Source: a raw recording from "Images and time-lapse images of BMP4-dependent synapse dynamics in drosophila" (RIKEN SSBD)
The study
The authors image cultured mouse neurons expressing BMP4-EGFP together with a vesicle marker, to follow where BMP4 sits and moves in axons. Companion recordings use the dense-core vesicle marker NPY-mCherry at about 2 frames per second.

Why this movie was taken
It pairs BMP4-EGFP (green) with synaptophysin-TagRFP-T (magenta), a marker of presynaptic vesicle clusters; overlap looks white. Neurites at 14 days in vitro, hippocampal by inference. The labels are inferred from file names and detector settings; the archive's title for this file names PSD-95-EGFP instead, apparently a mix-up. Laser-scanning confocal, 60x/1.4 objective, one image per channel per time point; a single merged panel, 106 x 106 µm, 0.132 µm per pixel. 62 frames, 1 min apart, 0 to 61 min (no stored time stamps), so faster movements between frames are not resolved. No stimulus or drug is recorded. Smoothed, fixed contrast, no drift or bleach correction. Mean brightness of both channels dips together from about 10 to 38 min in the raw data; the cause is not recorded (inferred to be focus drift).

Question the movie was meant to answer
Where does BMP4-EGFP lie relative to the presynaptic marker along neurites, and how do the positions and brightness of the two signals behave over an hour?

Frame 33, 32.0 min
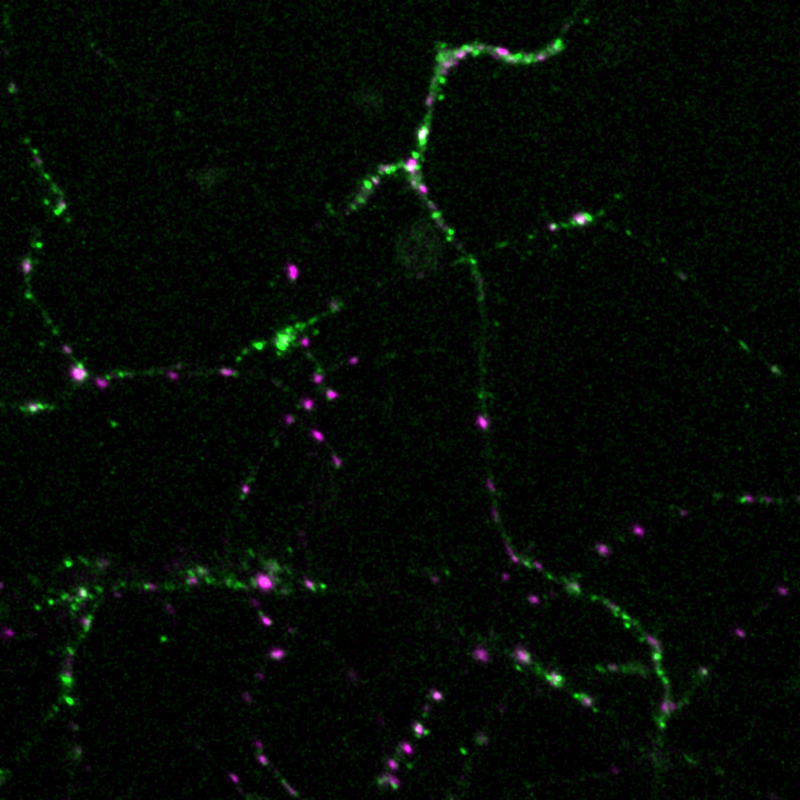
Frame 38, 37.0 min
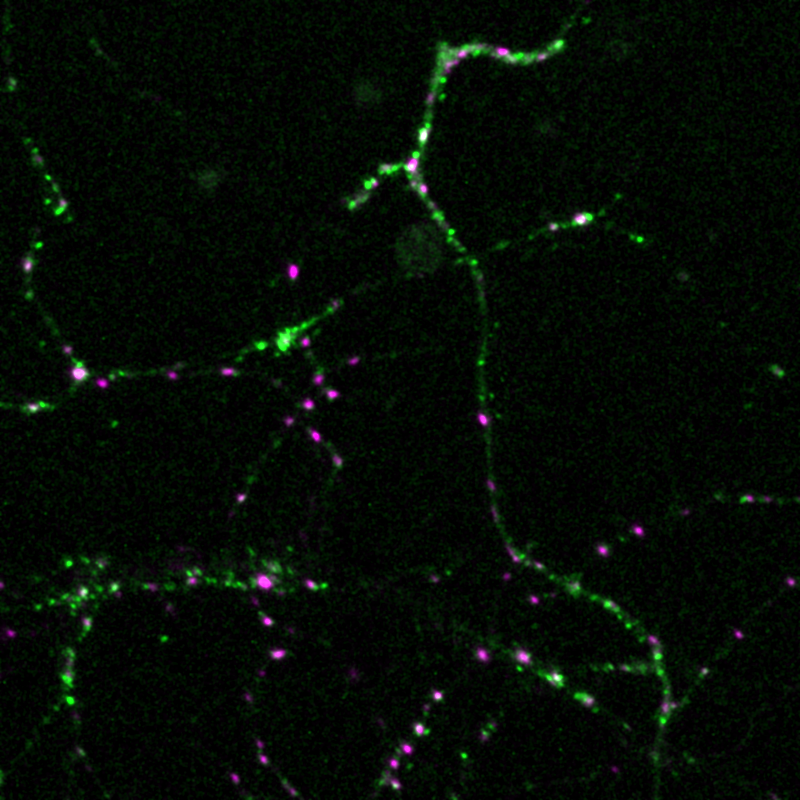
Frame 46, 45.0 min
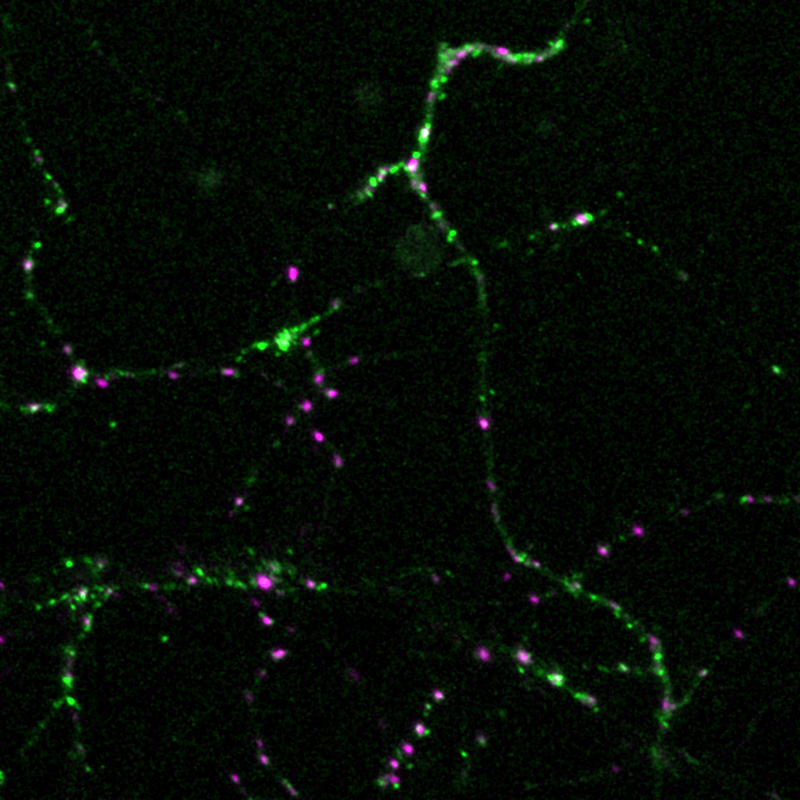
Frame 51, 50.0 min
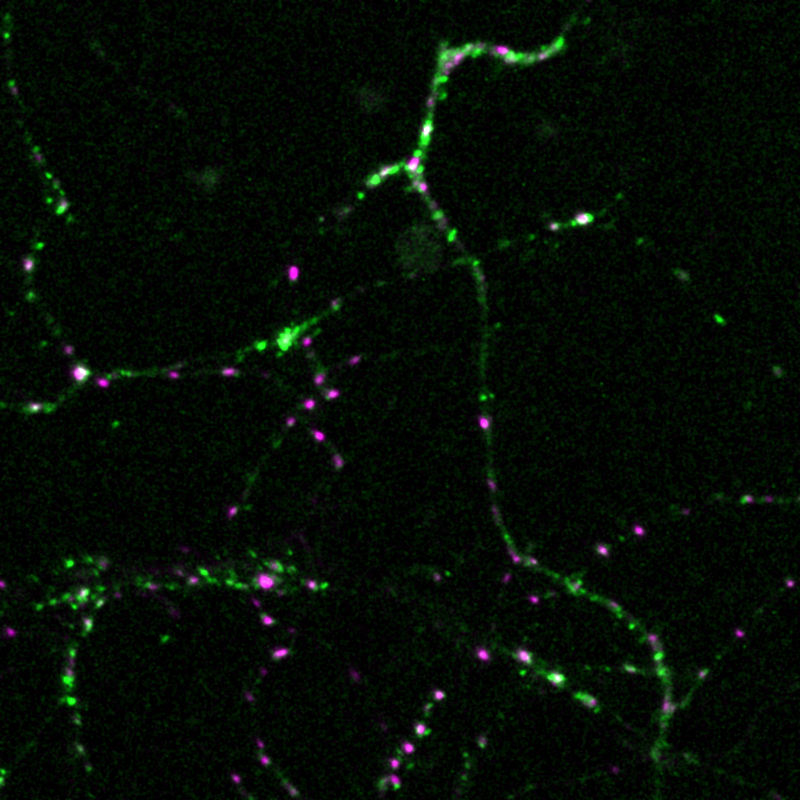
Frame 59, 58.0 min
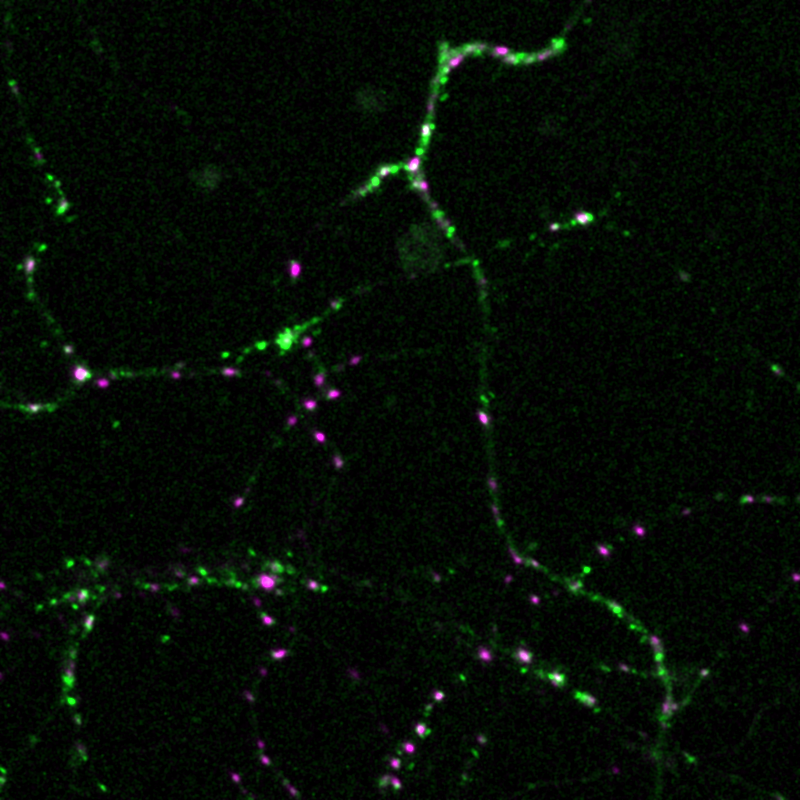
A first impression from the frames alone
A presynaptic cluster still for 30 min gains BMP4, shifts briefly toward the store, then makes a slow out-and-back excursion with its BMP4. Seen: the cluster is BMP4-poor and nearly fixed until about 31 min, then becomes mixed. At 33 min, when BMP4 is strong, it sits about 1 µm nearer the store than at 32 min, and it is back by 34 min. It then creeps away to about 2 µm beyond its start by 47-52 min and returns most of the way by 61 min, with BMP4 present. The change from fixed to mobile coincides with BMP4 arrival. Inference: an arriving carrier, or the force bringing it, may loosen or tow a vesicle pool. Alternatively, a varicosity slides as the thin process changes tension and the BMP4 gain is coincidental. The brief shift toward the store could also be the combined centre of two unresolved objects.

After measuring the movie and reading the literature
A parked synaptic cluster gains BMP4, then travels
One small cluster of synaptic vesicles that had stayed put for half an hour in a mouse neurite picked up the signalling protein BMP4 and, within about two minutes, began jumping along the neurite by up to 3.4 micrometres; three other clusters in the same movie left their places without visibly gaining BMP4, so the two events may be unrelated.

What cannot be settled comes first. Whether BMP4 caused this cluster to move is untested: there is one such event, at one frame per minute, with no membrane marker and no perturbation.

What is seen is clear. The cluster sits on a thin branch below the large BMP4 store. For 30 minutes it was a stationary synaptophysin spot (position SD 0.10 µm) with almost no BMP4 on it. At 31 min BMP4 stepped from 7 (SD 4.4) to 32 units, reached 74 at 33 min and then averaged 44; synaptophysin was unchanged. Returning focus is not enough to explain this, since the gain is about sixfold over the first 15 minutes while two fixed BMP4 blobs rose only 1.08- and 1.23-fold. Total local BMP4 rose 1.66-fold, and a weak spot already lay about 0.7 µm away, so some of it may have been redistributed.

At 33 min the whole cluster was 1.1 µm nearer the store with its old place empty; a minute later it was back. It then worked outward in jerks, including a 2.1 µm jump, parked at 2.7-3.4 µm from 47 to 55 min, and returned to 1.1 µm by 61 min, keeping its BMP4. The first reader was right about the event, low on its size, and wrong to call it a creep.

A vesicle packet travelling inside the neurite is the most likely reading. Two BMP4 blobs stayed fixed, a trace of synaptophysin remained at the old site, and the parking place lies near a synaptophysin spot present from the start. The fixed blobs are both on the store side, so sliding of the distal stretch, or a travelling varicosity, is not excluded. A faint packet further out shifted in the same minute, which either rival could also explain.

Of 96 starting sites, 4 show a clear departure of an isolated cluster, and only this one visibly gained BMP4; the best-measured other moved about 4.6 µm with no gain. BMP4 is therefore not required. Evidence the other way is the order of events here and one cluster in a crowded neurite that both gained BMP4 and shifted. The flagged loading events gave no clean loaded-but-still control.

Synaptophysin packets moving between boutons, merging and shedding, are well described; PMC2908741 is nearest (also). What I did not find in print is a stationary cluster followed through BMP4 loading and departure, but Higashi et al. 2018 could not be opened. The decisive test is two-colour imaging at about 2 frames per second with a membrane marker, comparing departures of loaded and matched unloaded clusters.

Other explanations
1. BMP4 arrival, or the force bringing it, loosens or tows the cluster (about 15%). For: 1 of 1 target event has the right order, with (542,571) a possible second case; BMP4 travels with the cluster. Against: 3 of 4 clear departures lack visible gain; in 69 tracked clusters BMP4 change does not correlate with mobility change (rho -0.05, p 0.69; the target is not in this set). BMP4 level on the target does not predict its step size after frame 34 (r 0.05). The BMP4 offset leads the motion weakly (rho 0.48, p 0.01), but drifts with time more strongly (rho -0.64). The converse test, whether loaded clusters stay put, is inconclusive: 4 loading events were flagged, but on inspection three are dim or crowded sites with BMP4 beside or passing them, and the fourth is (542,571).

2. A varicosity or the distal process slides with changing tension (about 20%). For: the distal packet moves in the same minute, and there is no membrane marker; PMC3512030 shows vesicle puncta moving with their boutons. Against: two BMP4 blobs stay fixed, but both lie on the store side, so distal sliding is not excluded by them; a residue stays behind; the distal packet does not keep a constant spacing.

3. A degradative or endosomal organelle carrying both proteins (about 4%). Against: synaptophysin is the same before and after loading. Untested by any marker.

4. Focus, drift, display or tracking artefact (about 1%). Focus recovers from frame 30, near the gain, but controls rose only 1.08- to 1.23-fold. The first tracker lost the cluster at frame 48; a check used a fixed search window instead.

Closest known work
Nearest: PMC2908741 (passages opened), the vesicle superpool in hippocampal neurons. Same: synaptophysin-labelled packets move both ways between boutons, merge and shed; its abstract mentions focal BDNF experiments (text seen cut off). Differs: no BMP4, and in the passages read no single stationary cluster followed through loading with a second cargo and departure. What is left as new is that one observation.

PMC7578807 (passages opened): vesicles freed from clusters move in ~1 µm bidirectional bouts on actin; puncta move intermittently, merge and split. Differs: seconds-scale tracking, no BMP4.

PMC3512030 (passages opened): synaptophysin-GFP in basket-cell axons. Same: most puncta stable, a subset appear, disappear or split over 1.5 h, packets revisit the same sites. Differs: cell type; puncta there followed the boutons' fill signal, which supports the moving-varicosity rival.

PMC3103415 (passages opened): synaptophysin packets and dense-core-like active-zone carriers move and pause together. Differs: 5-6 day neurons plus 1-2 days after transfection, other cargo.

PMC6884526 (passages opened): TrkB amphisomes stop at boutons and signal. Differs: the bouton is a stop, not the moving object.

PMC6785539 (passages opened): mouse hippocampal cultures, synaptophysin clusters lost after axon cutting; the words searched for returned no BMP4 passage.

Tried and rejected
- First tracker lost the cluster at frame 48 (2 µm jump) and its drift reference failed because one bead gave no fit. Replaced in a check.
- All-cluster linking: the target is not among the 69 long tracks; the row printed as 'target' is a neighbour. Used only for the population correlation.
- A check green offsets: many early values sit at the edge of the fit box, so the earlier BMP4 spot at +0.7 µm rests on the kymograph.
- Green offset leading the motion: confounded by a trend in time.
- Site census: 10 of 96 sites flagged as vacated. On inspection (by eye, not blinded) 4 are clear departures of isolated clusters; (542,571) is a shift; the other 5 lie in crowded or dense bundles and cannot be judged. The loading test misses the target itself.
- My first draft used the four flagged loading events as evidence that loaded clusters stay put. Withdrawn after inspection.
- Companion movie: cannot test a synaptophysin claim.
- Processing: 1-pixel smoothing and fixed contrast cannot create a 1-3 µm displacement, and no time averaging was used for the track. The display is clipped for the sister cluster's synaptophysin (about 254), so its intensity is a lower bound; its position is still usable.

